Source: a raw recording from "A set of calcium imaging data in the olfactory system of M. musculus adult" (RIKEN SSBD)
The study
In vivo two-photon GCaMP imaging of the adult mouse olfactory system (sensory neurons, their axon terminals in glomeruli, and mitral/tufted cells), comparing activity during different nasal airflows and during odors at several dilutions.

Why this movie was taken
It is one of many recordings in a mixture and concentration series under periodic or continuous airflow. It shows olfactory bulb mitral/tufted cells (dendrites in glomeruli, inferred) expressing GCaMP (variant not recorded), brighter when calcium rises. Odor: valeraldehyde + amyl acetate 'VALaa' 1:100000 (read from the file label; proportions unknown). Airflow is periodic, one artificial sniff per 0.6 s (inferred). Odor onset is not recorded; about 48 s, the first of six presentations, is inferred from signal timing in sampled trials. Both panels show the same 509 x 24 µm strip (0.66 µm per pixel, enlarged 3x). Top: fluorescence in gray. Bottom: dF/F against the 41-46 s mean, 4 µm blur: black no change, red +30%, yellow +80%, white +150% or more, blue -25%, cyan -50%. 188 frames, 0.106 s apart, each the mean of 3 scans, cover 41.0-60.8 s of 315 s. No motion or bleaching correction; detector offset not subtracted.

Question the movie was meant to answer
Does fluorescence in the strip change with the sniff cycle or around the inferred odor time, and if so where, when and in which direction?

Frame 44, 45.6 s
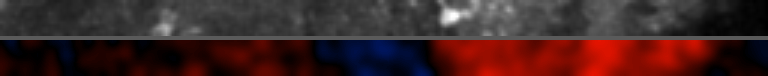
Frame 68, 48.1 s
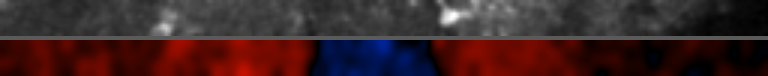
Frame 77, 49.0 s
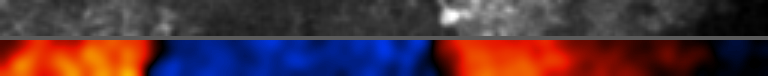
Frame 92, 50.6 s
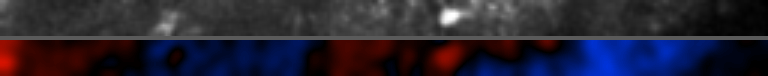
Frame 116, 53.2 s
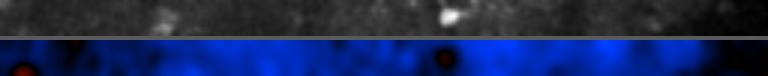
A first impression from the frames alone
A glomerulus-sized domain loses its sniff peaks while the adjoining domain is strongly excited. Seen: at 49.5 and 50.0 s this stretch is below its mean right up to a sharp border with a domain near 140% above its mean. At 42.8 s, about 12 sniffs before 50.0 s and so at a similar phase, it was near its mean. Earlier notes measured a loss of about 10 points, reversed by 50.4 s, and the same loss in a companion recording. Inference: lateral inhibition may cancel airflow drive, so suppression shows mainly while sniffs supply excitation. This is consistent with the much smaller loss noted under continuous airflow. Reduced sensory input, through receptor antagonism in the mixture or presynaptic inhibition, could look the same.

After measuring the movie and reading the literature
Odor roughly halves one domain's sniff rhythm
In two recordings of one patch of mouse olfactory bulb, an odor that strongly excited one area cut the neighbouring area's response to puffs of air by about half for two sniffs; what causes the cut is untested.

What causes the loss cannot be tested with these files: no single odors, no later presentations, no sensory-axon imaging in this field, no drugs. What follows is about one field, seen in four recordings of one presentation each.

Each artificial sniff lights up most domains of this bulb strip even without odor. At odor onset the leftmost domain brightens about fourfold for two sniffs, while the domain just past the dim bright profile does the opposite. The first reader saw this correctly. Sniff peaks there normally reach 25% above the mean. In 4 of 4 odor sniffs, two in each periodic recording, they stayed below it (-5, -3, -16, -7%), under all 28 reference sniffs of each movie. The rhythm persisted at about half amplitude with unchanged phase, so 'loses its sniff peaks' is too strong. It was nearly normal one sniff later.

The loss is local: about 90 um, deepest away from the bright border, with the next domain inside its own range and a far, strongly sniff-driven domain slightly raised. Not everything is clean. In movie 34 the bright profile also dips slightly and the sniff before odor was already a little low. Display scaling, frame averaging, in-plane motion and detector undershoot do not explain the effect, although a small crosstalk term in the main movie is not excluded.

The first reader proposed that suppression shows mainly while sniffs supply excitation. Losses are indeed 26-42 points at peaks and 7-14 at troughs, and fit a gain of about one half. Three things weaken this. The odor response is itself pulsed, so inhibition and sniff peaks coincide. Under continuous flow the domain still dips with each odor pulse (r = -0.77 in 2 of 2 movies), averaging 5-6%. And a calcium signal near its floor between sniffs cannot fall far. Pulsed subtraction and division are not separated here, and absolute losses cannot be compared between airflow modes.

Lateral inhibition is an inference at about 50%. Reduced sensory drive is nearly as likely. Published evidence points both ways: suppressed mitral/tufted glomeruli survive GABA-B block but need glutamate receptors (PMC8578712), while suppression usually accompanies reduced glutamate input (PMC8059884), and receptor antagonism is common (PMC7335155).

Odor-suppressed glomeruli in fields with excited ones are well known; PMC8578712 is the nearest paper opened. What remains is a phase-resolved measurement of the cut in an airflow-driven rhythm. The probable source, Iwata et al. 2017, could not be opened and may already plot it.

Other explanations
1. Reduced sensory input: receptor inhibition or antagonism by the odor, or presynaptic inhibition. Predicts the same traces, including pulsed dips under continuous flow. Receptor-level antagonism is common in vivo (PMC7335155). GABA-B alone is less likely (PMC8578712). About 45%.

2. Detector undershoot or crosstalk. Against: loss is deepest at columns 260-280, about 120 px from the bright border; the region beside the second excited domain rises; at 50.32 s the bright domain is still +60% while B1 is +4%. For: the loss also correlates with the bright domain (r = 0.94 and 0.87) and keeps a joint coefficient of 2.3 against 6.0 for the sniff in the main movie (-0.3 against 10.2 in 34), so a small contribution there is not excluded. About 2%.

3. Tissue displacement or focus: measured shift within the domain at most about 0.1 px; axial shift was not measured directly. About 2%.

4. Missed or weaker airflow pulse: domain D keeps full sniff peaks, +44 to +48% against +37%. P keeps its peaks in main but is low for the first odor sniff in 34 (6.9%; reference minimum 11.5%). D's rise may include light from the excited domain. Under 1%.

5. Spontaneous fluctuation: outside every control window in both periodic movies. Under 1%.

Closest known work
NEAREST, OPENED: PMC8578712. M/T GCaMP6f in glomeruli under controlled inhalation; odor suppresses some glomeruli in a field where others are excited; this persists under GABA-B block and is eliminated by APV+NBQX. Same: odor-suppressed M/T glomeruli. Left as new: phase-resolved size of the loss from an airflow-driven rhythm (about half), in 2 recordings; not found in the passages read.

PMC8059884 (opened): suppressive M/T calcium responses, 1.8% of glomerulus-odor pairs anesthetized and 21% awake, nearly always with reduced glutamate.
PMC6597857 (opened): artificial inhalation; inhalation-locked suppression in 9% of mitral and 2% of superficial tufted responses; detection depends on baseline activity, much as seen here.
PMC11908152 (opened): more excitation goes with more suppression in subsets of M/T glomeruli; no sniff-phase measure in the passages read.
PMC6367436 (opened): strong lateral inhibition from about 5% of spots, unorganised in space, mostly onto cells locked to the first half of respiration.
PMC7335155 (opened): mixture antagonism in sensory neurons; supports the rival.
PMC3027679 (opened): rat; nasal airflow drives respiratory M/T rhythm.
PMC13116878 (opened): cites Iwata 2017 for airflow-driven M/T glomeruli.
PMC3610170 (opened): sniff-locked M/T fluorescence in clean air.
PMC6474342 (Economo 2016): not in the open collection, unverified.

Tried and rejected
Rejected: strip-wide dimming, in-plane motion, saturation, repeated frames, missed airflow pulse. The -0.4 to -0.75 px apparent shift at odor vanished when the excited border was left out of the box. Suppression of B2 rejected: inside its own null and not repeated.

DATA HANDLING: each frame averages 3 scans, giving 5.6 frames per sniff; this can blunt peaks but equally in reference sniffs, and cannot create a loss restricted to one domain. Color scaling is excluded, since gray and color panels agree. Single-frame excerpts do alias sniff phase, which is why the first reader's frame pair is imprecise; full traces remove that. Unknown display floor and unsubtracted detector offset make percentages and the 40-44% 'floor' approximate. The odor window was chosen after seeing the data, control windows overlap, and the bootstrap treats neighbouring frames as independent, so its intervals are too narrow.

NOT TESTABLE: absolute loss across airflow modes (display levels differ about 1.6-1.9-fold; a bright cell is present only in the periodic movies); the dark strip as offset control (residual SD 12.6%).

